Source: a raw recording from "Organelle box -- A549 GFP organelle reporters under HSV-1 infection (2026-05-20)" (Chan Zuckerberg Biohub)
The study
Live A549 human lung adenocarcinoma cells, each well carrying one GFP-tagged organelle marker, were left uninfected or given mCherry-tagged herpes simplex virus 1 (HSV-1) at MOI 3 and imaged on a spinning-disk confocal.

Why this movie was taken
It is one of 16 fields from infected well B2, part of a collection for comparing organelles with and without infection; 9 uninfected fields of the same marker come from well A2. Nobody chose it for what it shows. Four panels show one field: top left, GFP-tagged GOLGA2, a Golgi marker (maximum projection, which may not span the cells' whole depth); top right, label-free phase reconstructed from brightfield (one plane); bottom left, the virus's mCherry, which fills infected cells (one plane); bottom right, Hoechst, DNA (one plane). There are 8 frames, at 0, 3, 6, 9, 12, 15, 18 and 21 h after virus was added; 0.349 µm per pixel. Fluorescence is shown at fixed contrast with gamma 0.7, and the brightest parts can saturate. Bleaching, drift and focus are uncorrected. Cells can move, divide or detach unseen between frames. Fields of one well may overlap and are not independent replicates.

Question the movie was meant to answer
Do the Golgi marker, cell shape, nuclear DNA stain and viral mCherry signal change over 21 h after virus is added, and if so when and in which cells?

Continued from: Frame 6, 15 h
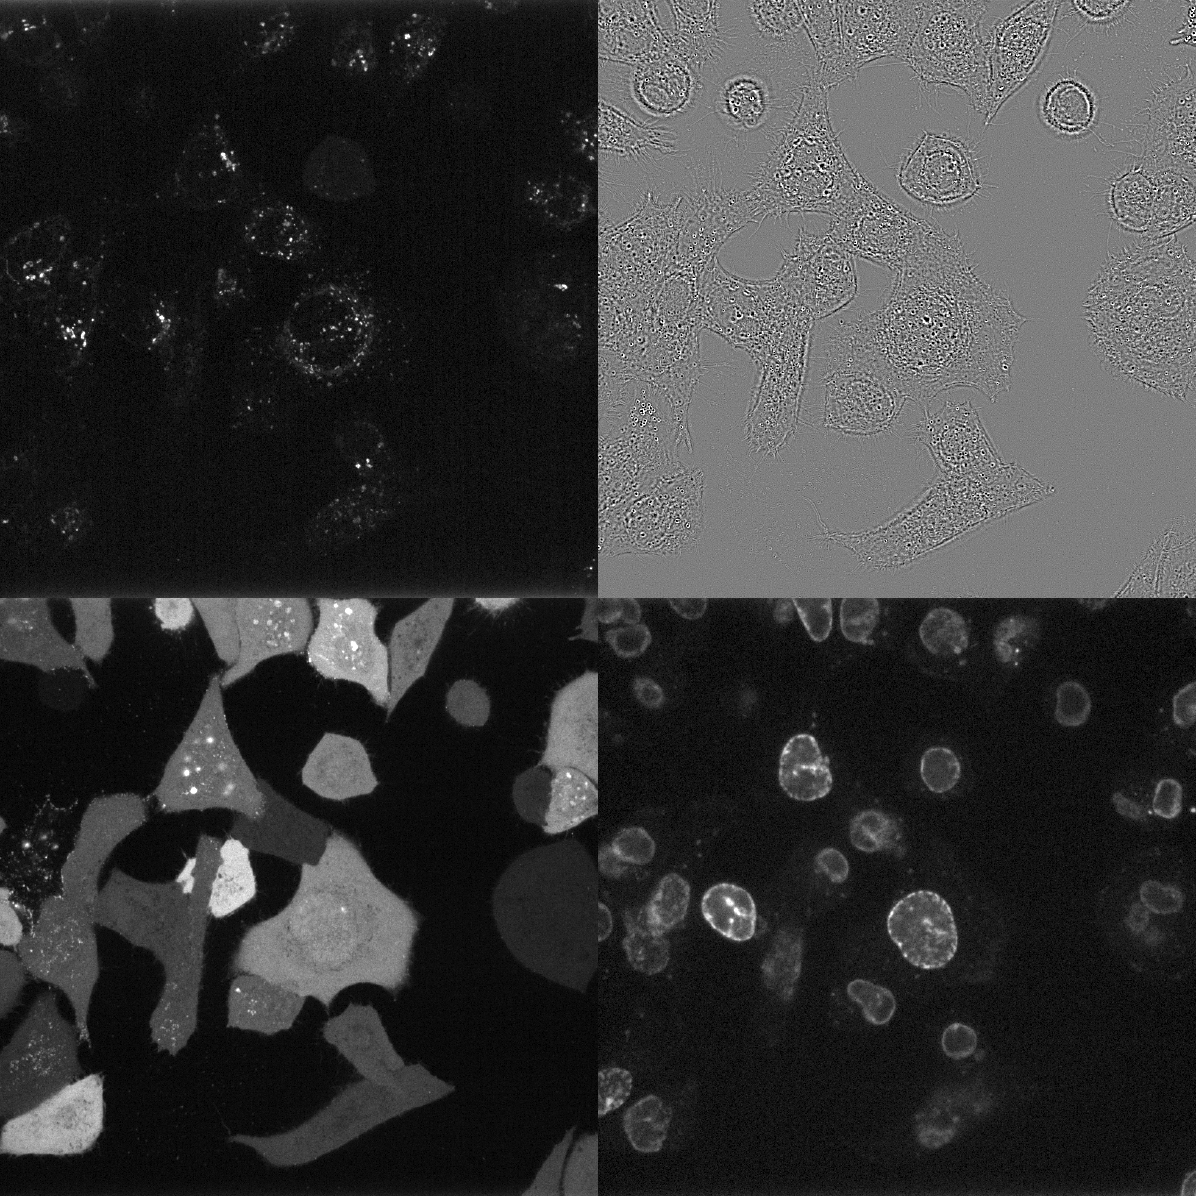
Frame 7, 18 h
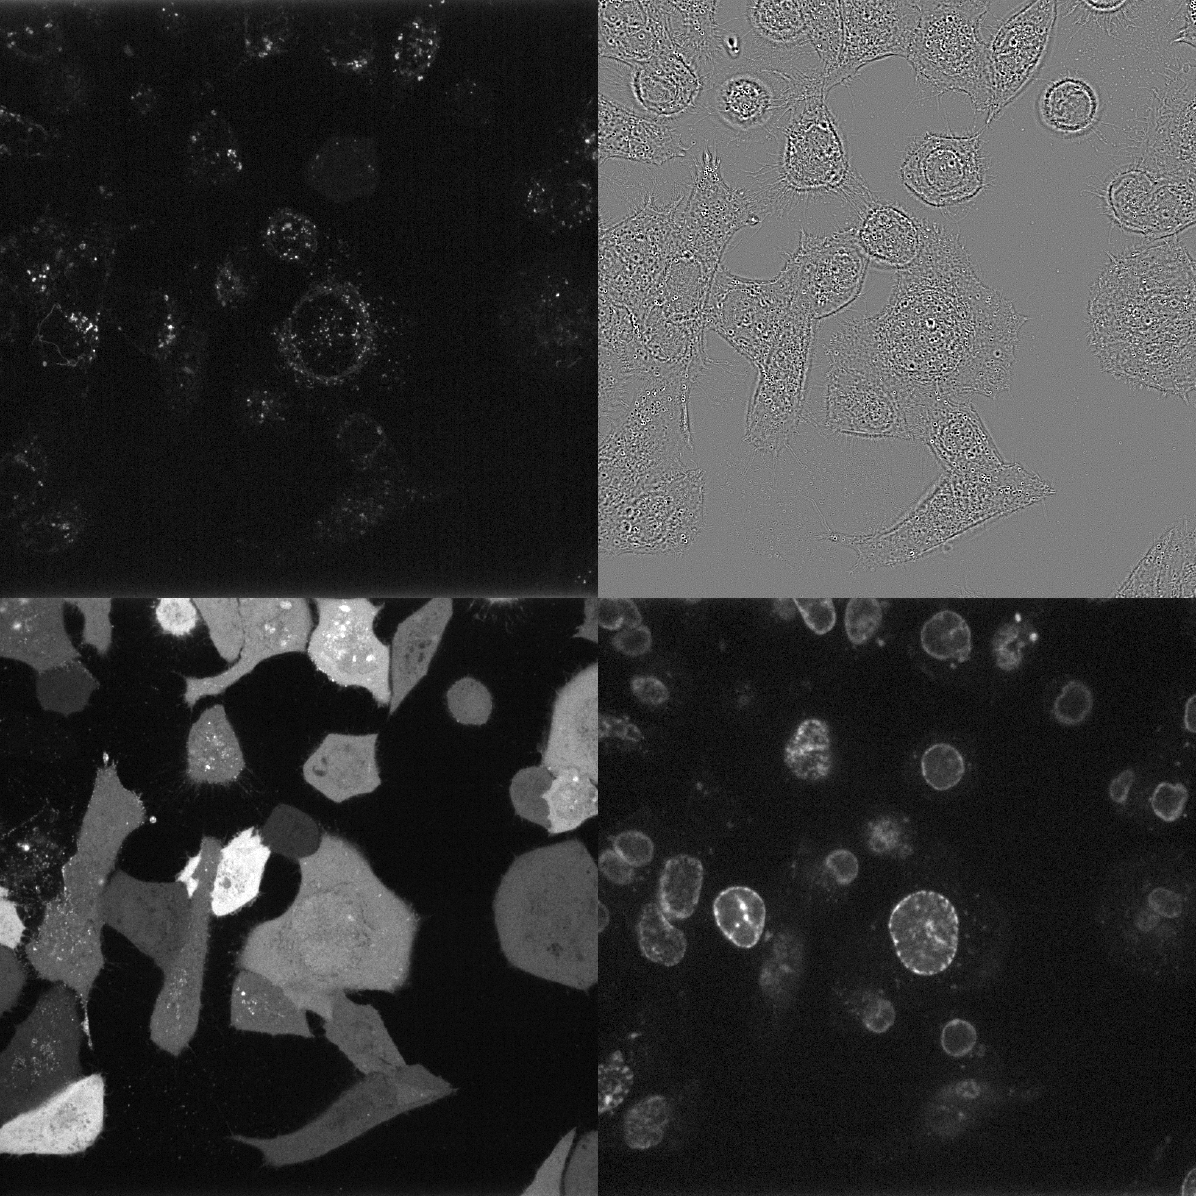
Some infected cells now draw in, while others stay flat. The triangular cell withdraws its long arms into a small body fringed by retraction fibres, losing more than half of its spread area. The linking cell balls up against the large cell to roughly half its area, breaking the bridge between the linking and triangular cells. Actomyosin contraction and adhesion loss probably drive this. The linking cell rounds while its mCherry is still dim, whereas the brighter large cell stays flat, so viral protein level still does not predict shape.

Golgi dispersal advances: the triangular cell's cluster breaks into specks, the upper daughter's fades to a faint arc, and the compact cluster inside the broad cell's outline, probably the neighbour's, breaks up as mCherry there rises about fourfold. Focus may add to the dimming. Thin GOLGA2 threads in one island cell may be Golgi tubules.

Vacuolation spreads: mCherry-free holes open in the diffuse-GOLGA2 cell, and a cluster of small ones appears in the broad cell.

The triangular cell's Hoechst turns from rim to mottled clumps, perhaps because rounding moved its nucleus. The rounded island cell that turned faintly positive at 15 h brightens about fourfold; its rounded neighbour with faint Hoechst stays dark.

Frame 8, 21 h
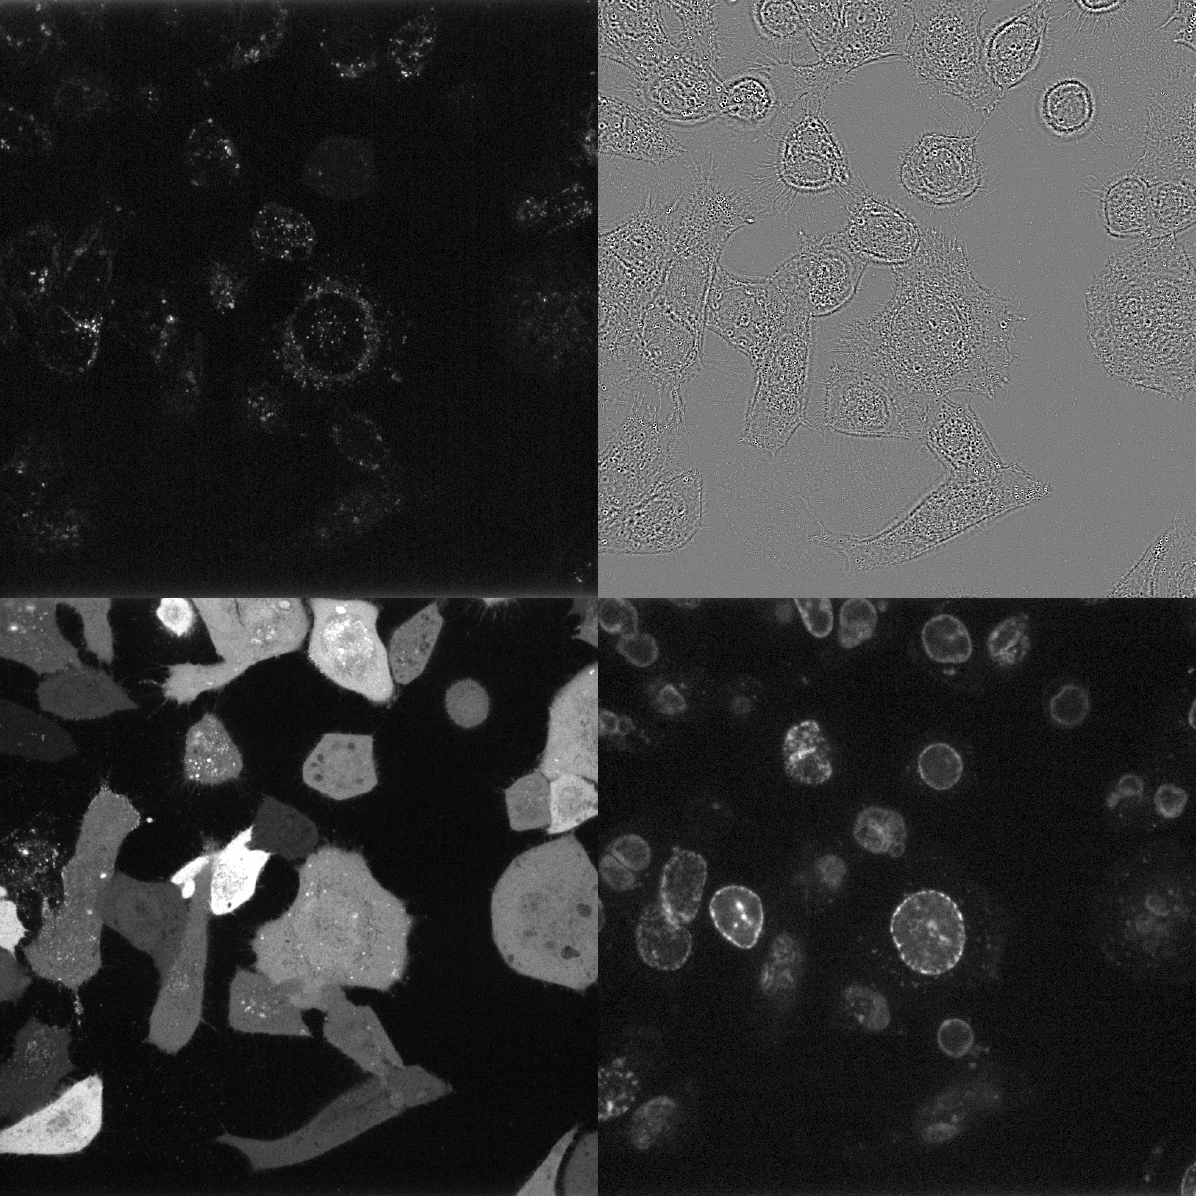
Late infection now shows as spreading vacuolation and limited retraction, without visible mass lysis. The broad cell's mCherry rises by another half, and the small holes that opened there by 18 h give way to large ones, while holes multiply in the diffuse-GOLGA2 cell; these are probably swollen endosomal or other vacuoles that exclude the protein. The large cell gains mCherry puncta and draws in part of its margin. Its nucleus keeps its rim and is still enlarging slightly, to about twice its area at 0 h. Another cell at the island's edge turns faintly positive, so expression is still starting in late cells.

Rounding again proves reversible: the linking cell partly re-spreads, regaining about a quarter in area, and the recently positive rounded island cell flattens and elongates. Its rounded neighbour stays dark.

GOLGA2 stays dispersed after the linking cell re-spreads, so rounding alone does not explain its loose Golgi; the upper daughter's arc becomes a ring of specks. The triangular cell's clumped chromatin persists in focus, making a real nuclear change more likely.

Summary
HSV-1 is known to express its genes and copy its DNA in the nucleus, then use host membranes for late assembly. At 0 h, most of these A549 cells hold a compact, perinuclear GOLGA2 cluster, textured chromatin and no mCherry. By 3 h, several edge cells retract or round. One has probably divided by 6 h, and the large-nucleus cell re-spreads.

Viral expression is clear in a minority of cells at 6 h, widespread by 9–12 h, and still starting in some at 15–21 h, so cells given virus together progress at different rates. From 6 h, and in many cells by 12 h, Hoechst moves into rims and strands, probably because replication compartments displace host chromatin. The large nucleus swells throughout, from about 310 to 640 µm²; chromatin margination and nuclear swelling are known in HSV-1 infection (PMC6832731).

Golgi clusters break into specks from 6 h, first in several mCherry-positive edge cells, and most are dispersed by 21 h. Late cells develop vacuoles and some retract, yet most stay attached, with no mass lysis.

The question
Largely answered. All four features change. mCherry rises clearly from 6 h, in different cells at different times (6, 12, 15, 21 h). Chromatin rims first appear mainly in early mCherry-positive cells and spread by 12–15 h. The share of bright GOLGA2 in large clusters falls from about 95% at 0–3 h to 76% at 6 h, 36% at 12 h and 12% at 21 h; the clearest loosening before mCherry is in cells rounded at 3 h, one probably mitotic. Shape changes begin at 3 h, vary between cells and can reverse.

In three uninfected fields, large clusters hold about 95% or more of bright GOLGA2 throughout and islands spread towards confluence; here cell cover falls from about 68% to 58%. Two more infected fields also lose compact Golgi and gain rims. Dispersal and failure to spread therefore go with infection rather than bleaching. Hoechst also dims in uninfected cells, so its dimming alone says little.

Limits remain: these are one infected and one uninfected well, handling could differ between them, the large cell's Golgi began loose, and three-hour gaps make some identities uncertain.

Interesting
1. Rounding can precede visible viral expression and reverse. The large cell contracts at 3 h and is flat by 6 h; an edge cell is round and barely positive at 12 h, tenfold brighter at 15 h. Early contractile signalling or stress could do this. The sequence is fairly certain, its cause is not. Test: faster imaging with mock and UV-inactivated virus, plus a ROCK inhibitor.

2. The linking cell's mCherry stays dim and flat from 12 to 21 h, yet its Golgi disperses and its chromatin is remodelled. Infection may be stalled, or Golgi loss may need little viral protein. In infected neurons, Golgi breakup involves Src and dynamin-2 (PMC5572415). Moderately sure. Test: stain ICP4, ICP8, a late glycoprotein and microtubules; inhibit Src; block viral DNA replication with acyclovir.

3. mCherry-excluding holes appear in the small bright cell by 12 h, and in the diffuse-GOLGA2 and broad cells by 18 h, becoming more numerous or larger at 21 h. Swollen endosomes or macropinosomes are likely, but lipid droplets are possible. The holes are certain, their identity is not. Test: dextran uptake, LAMP1 and lipid dyes, electron microscopy.

